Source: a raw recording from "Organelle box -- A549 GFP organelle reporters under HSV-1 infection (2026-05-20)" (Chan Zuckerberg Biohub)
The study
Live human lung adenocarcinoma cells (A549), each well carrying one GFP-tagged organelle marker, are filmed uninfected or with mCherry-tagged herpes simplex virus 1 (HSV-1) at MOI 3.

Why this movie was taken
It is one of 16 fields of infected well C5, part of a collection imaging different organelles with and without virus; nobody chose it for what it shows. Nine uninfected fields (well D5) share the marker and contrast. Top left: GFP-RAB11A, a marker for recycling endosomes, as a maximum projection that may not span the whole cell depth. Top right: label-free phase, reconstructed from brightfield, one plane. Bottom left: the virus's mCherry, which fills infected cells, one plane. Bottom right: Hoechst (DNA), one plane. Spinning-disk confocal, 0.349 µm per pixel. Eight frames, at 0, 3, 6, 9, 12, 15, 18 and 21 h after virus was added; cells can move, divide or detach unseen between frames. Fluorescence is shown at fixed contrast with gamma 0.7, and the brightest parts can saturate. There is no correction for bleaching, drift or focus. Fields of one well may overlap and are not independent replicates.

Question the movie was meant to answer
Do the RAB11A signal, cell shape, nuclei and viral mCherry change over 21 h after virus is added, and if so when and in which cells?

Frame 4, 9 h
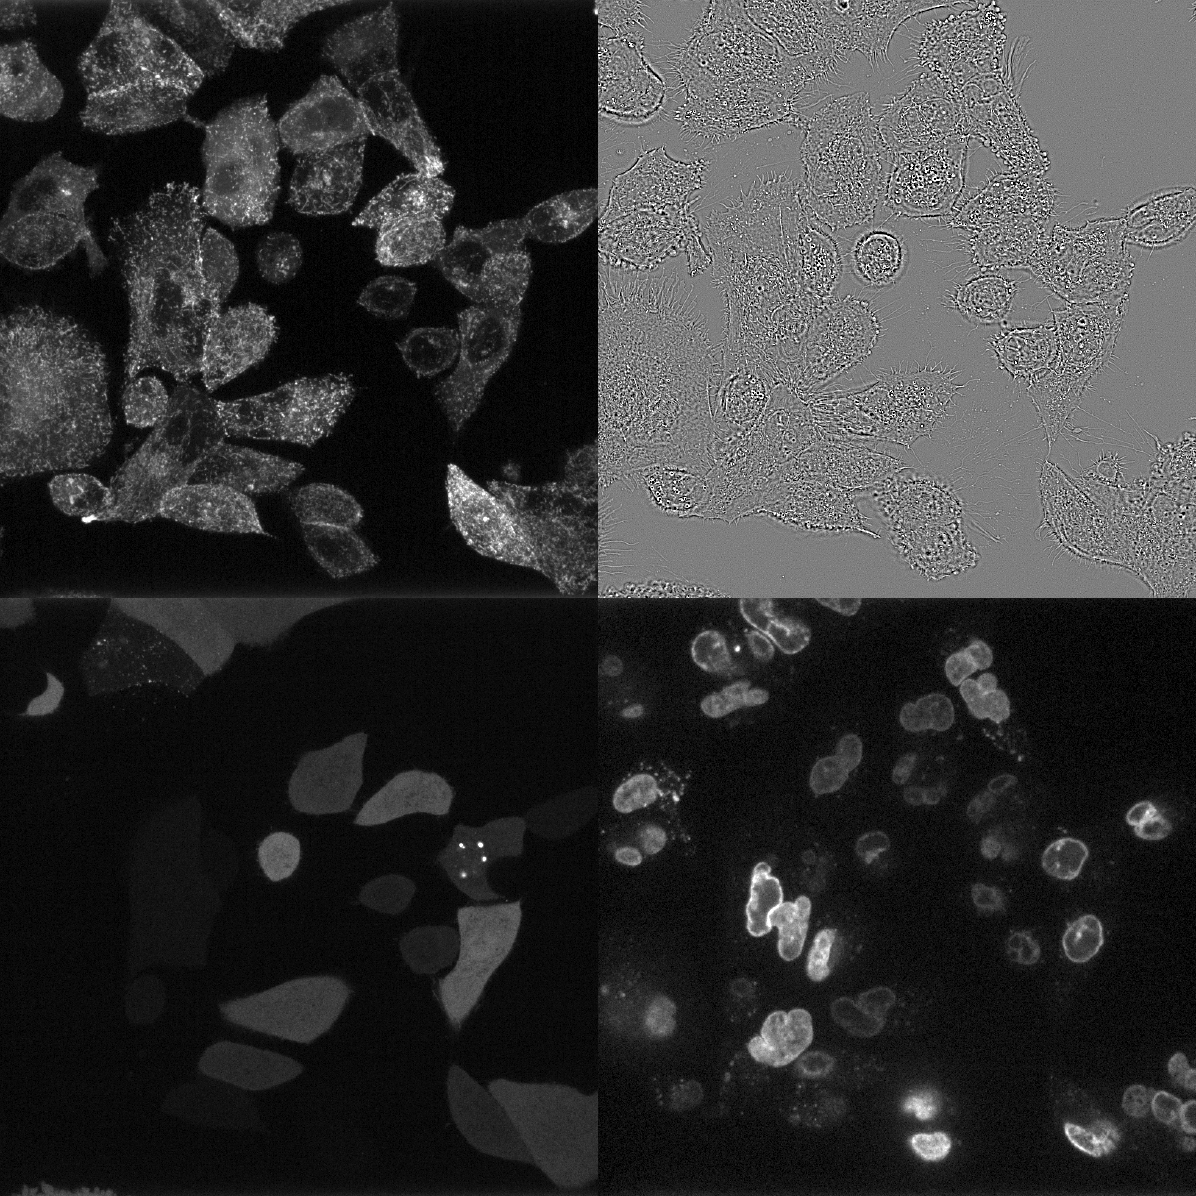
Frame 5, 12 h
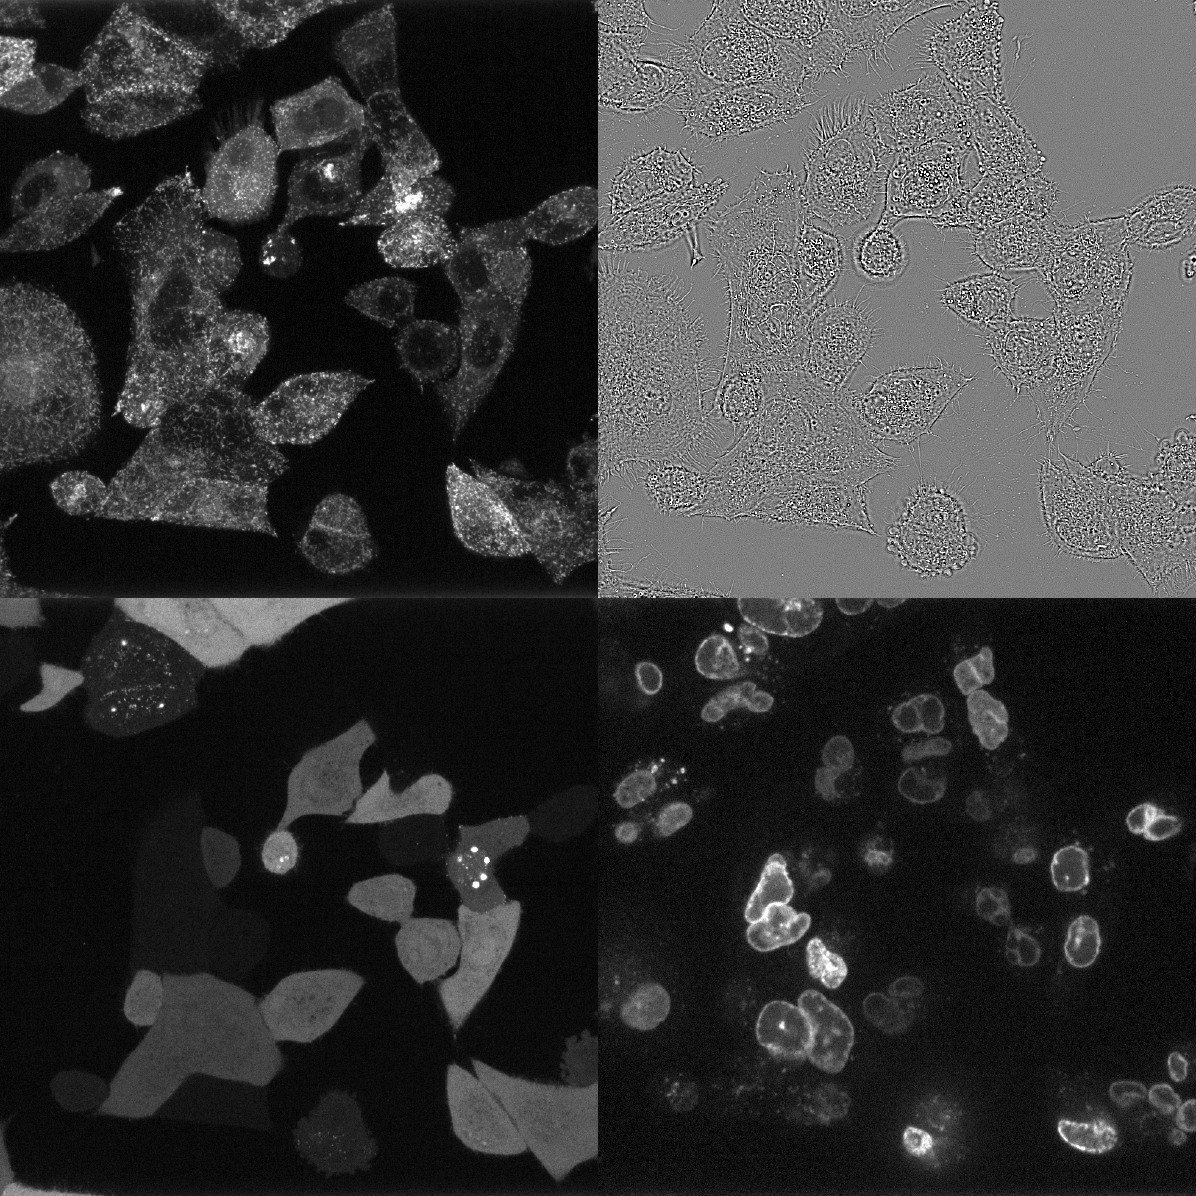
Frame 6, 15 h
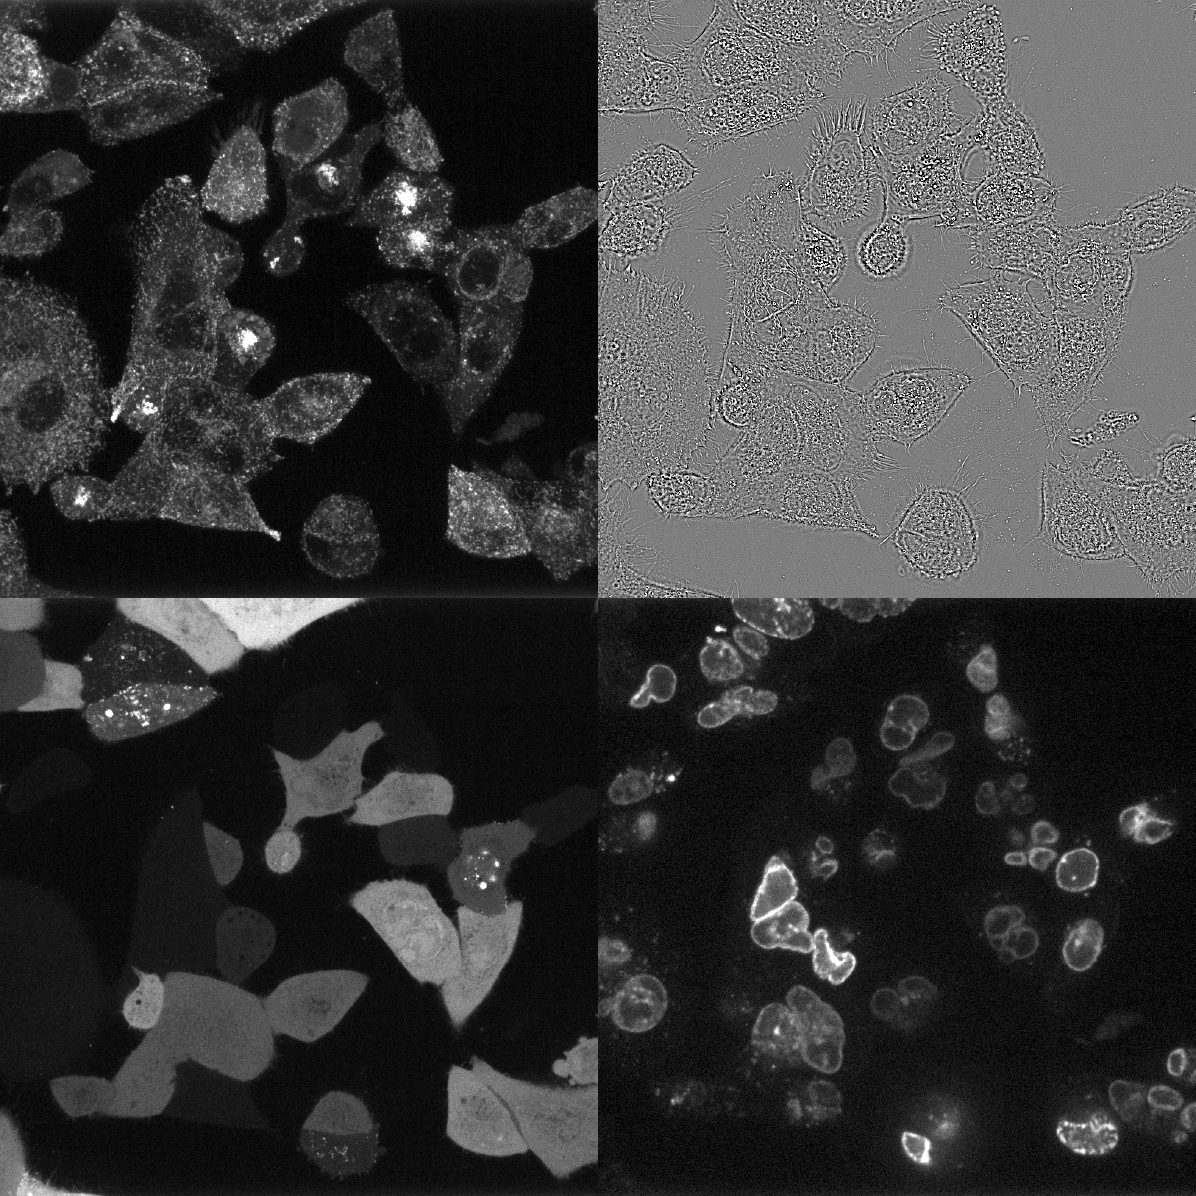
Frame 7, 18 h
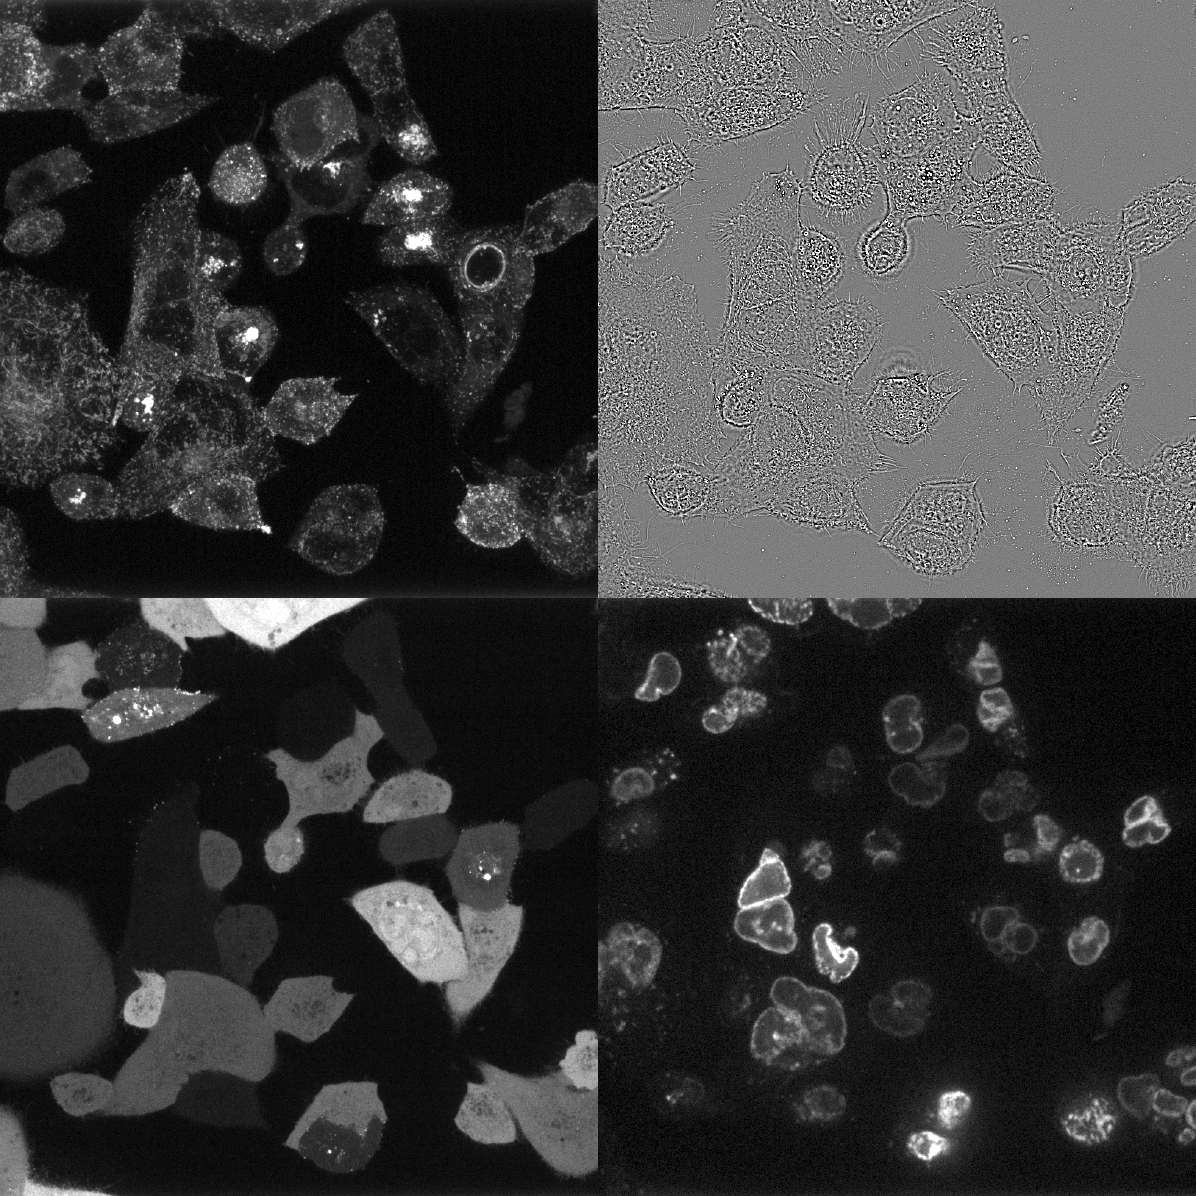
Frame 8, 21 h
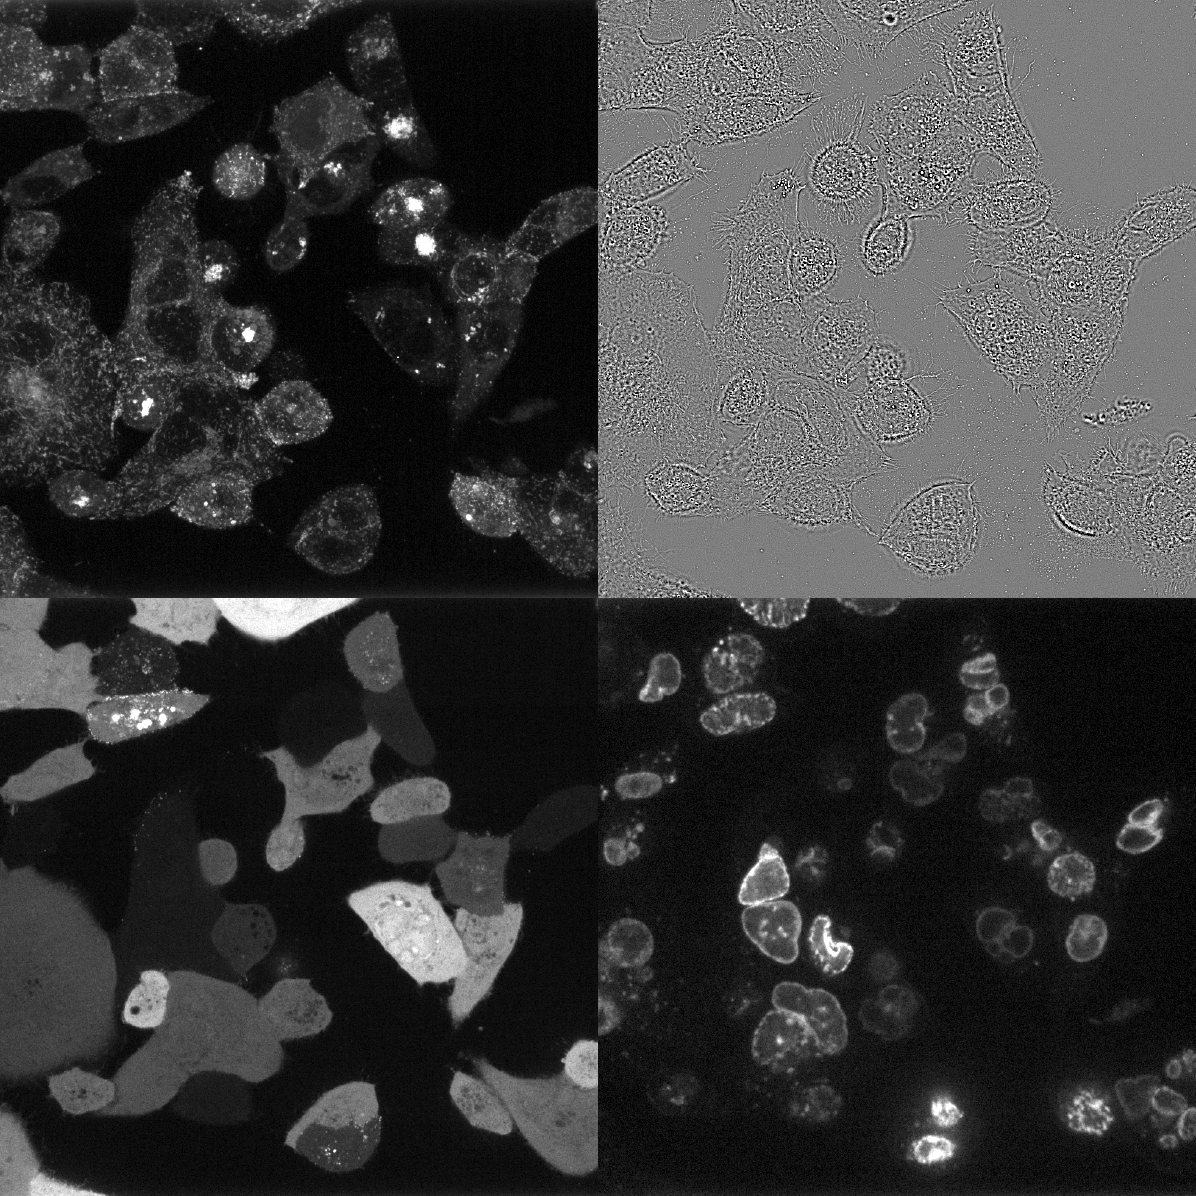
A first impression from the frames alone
An early-positive cell stays at low mCherry for 12 h and is overtaken by a late responder. Seen: the tall central cell is faintly positive at 9 h and still about as faint at 21 h, although its two nuclei carry some of the most conspicuous chromatin rims. The large left cell first shows mCherry at 15 h yet is visibly brighter than it by 18 h. Cells thus differ in how far expression climbs, not only in onset, which the notes emphasise. Inference: infection here may stall after chromatin displacement, for example through host shutoff, viral genome silencing or a defective genome; fusion with a negative partner could also dilute the signal. Cell thickness affects single-plane brightness.

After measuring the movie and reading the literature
Infected cell stays dim despite reshaped nuclei
One herpes-infected cell showed the viral red marker by 9 hours but only about doubled in brightness over the next 12 hours, although both its nuclei took on the look of infected nuclei, while two touching cells that started about as faint rose more than twentyfold and a later-starting cell ended five to six times brighter.

The comparison holds; the stall does not. Cause is untested: there is no viral-protein or genome stain and no mCherry z-stack.

Seen. The tall cell is negative at 6 h, reads 13 at 9 h and 22 at 21 h. The left cell is negative until 12 h, equals it at 15 h and is 5-6 times brighter by 18-21 h. 'About as faint' is a little strong, since the tall cell rises 1.7- to 2.1-fold. Two touching cells equally faint at 9 h (8 and 15) rose 22- and 37-fold. Of 7 non-edge cells at level 5-30 at 9 h in four infected fields, 2 rose less than threefold, both in this field; one of these, the tall cell, is clearly rimmed. Overtaking itself is ordinary: 7 of 24 non-edge tracks.

When it differs. From 12 to 21 h the tall cell rises 1.60-fold against a median of 1.57. From 9 to 12 h it rises 1.29-fold against 2.69. It lacks the early surge; it does not stop later than others do.

Nuclei. Rim/core in the upper nucleus goes from 0.77 to 2.16 between 6 and 9 h; the lower reaches 1.77 by 21 h, above the control 95th percentile of 1.12-1.18. Rimmed chromatin is known to accompany viral replication compartments (abstracts); replication here is inferred. Evidence against general uncoupling: rim and mCherry correlate at 9 and 12 h (rho 0.27), and at 12 h low-mCherry nuclei are rimmed no more often than negatives (25% and 26%, versus 62% of bright). At 21 h the link is gone (0.01). Dim-but-rimmed is an exception: 7 of 158 nuclei at 21 h.

Could the data form produce it? mCherry is a single plane, so height matters. Against this, 7 other cells with large footprints read 339-853, and footprint does not lower level (rho 0.10). Footprint is only a proxy. The GFP projection is not used for levels, but it cannot separate fusion from overlap. Three-hour sampling could hide a division.

Explanation. Low reporter dose or rate from the start fits best (about 50%); fusion probably occurred but dilutes too little; Hoechst load is a weak correlate.

Repeats: clear in 1 of 3 other infected fields, C_5_12 (56>82 beside 39>327). Nearest paper: PMC5676043, where about 10% of cells slow or stop, mostly after division. What remains new is small: the live pairing of low reporter with chromatin rims in a few cells of one well.

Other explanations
1. Fusion dilution. For: two abutting cells with one nucleus each at 6 h, one mCherry sheet with two nuclei at 9 h, staggered rims. Overlap not excluded. Against as main cause: dilution is about 2-fold and one-off, the gap to neighbours 6-20-fold; an adjacent apparently fused two-nucleus cell reaches 163. Fusion real about 60%; main cause about 10%.

2. Single-plane thickness or focus. For: one plane, flat cell. Against: of 8 tracked cells with footprint >=12,000 px, the other 7 read 339-853 at 21 h; footprint does not lower level (rho 0.10, p 0.66, n=24). Nuclear and cytoplasmic levels agree. Footprint is only a proxy for height; the decisive z-integral cannot be run. About 10%.

3. Hoechst load. For: upper nucleus very bright; pooled rho -0.13 (p 0.09, 15 h) and -0.15 (p 0.045, 21 h). Against: weak, no single field significant. About 7%.

4. Division after onset. Against: two nuclei already separate at 3 h, none seen dividing; 3 h gaps could hide one. Under 5%.

5. Bleaching or display scaling. Against: neighbours rise in the same frames. Under 3%.

6. Host shutoff or silencing: not testable here.

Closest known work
Nearest: PMC5676043 (opened): single-cell HSV-1 CFP reporter; onset, slope and total vary (CV 0.34, 0.74, 0.88), and in about 10% of cells expression slows or stops, largely explained by division. Same: early reporter onset with a low or flat course. Differs: 12 h only, no chromatin rim score in the passages read, no division seen here. Left as new: only the live pairing of a low course with chromatin rims, in a few cells.

PMC6570482 (opened): timing and rate vary between cells; abortive cells. Fibroblasts, ICP4-YFP.
PMC5671993 (opened): single-cell mCherry profiles with Hoechst tracking; onset spread.
PMC12153267 (opened): progeny only above a late-protein threshold; sorted endpoint.
PMC5138200 (opened): number of expressing genomes is limited; slower mCherry where fewer start.
PMC7948757, PMC10901367, PMC10374626 (opened): heterogeneous HSV-1 stages, kinetics and cell states.
PMC5378911, PMC6832731 (abstracts only): chromatin marginalisation with replication-compartment growth.

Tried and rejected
Late stall: rejected as specific to this cell, since its 12-21 h and 15-21 h rises equal the median. Rim predicting mCherry: holds modestly at 9 and 12 h (rho 0.27), gone at 21 h. Tracking: 41 unique tracks, 17 touching the edge, some tiny; most cells were not trackable, so 2 of 7 is not a population rate. Rim scores of the left and lower two-nucleus cells were unstable where nuclei touch; one late left-cell score was 1.18 and a second method gave 1.46 at 21 h, so the bright comparison cell is itself somewhat rimmed. The far-right dim cell (18>29, rim 1.82) touches the edge; the lower dim cell (11>31) has no rim (0.87). Thickness tested only by footprint.

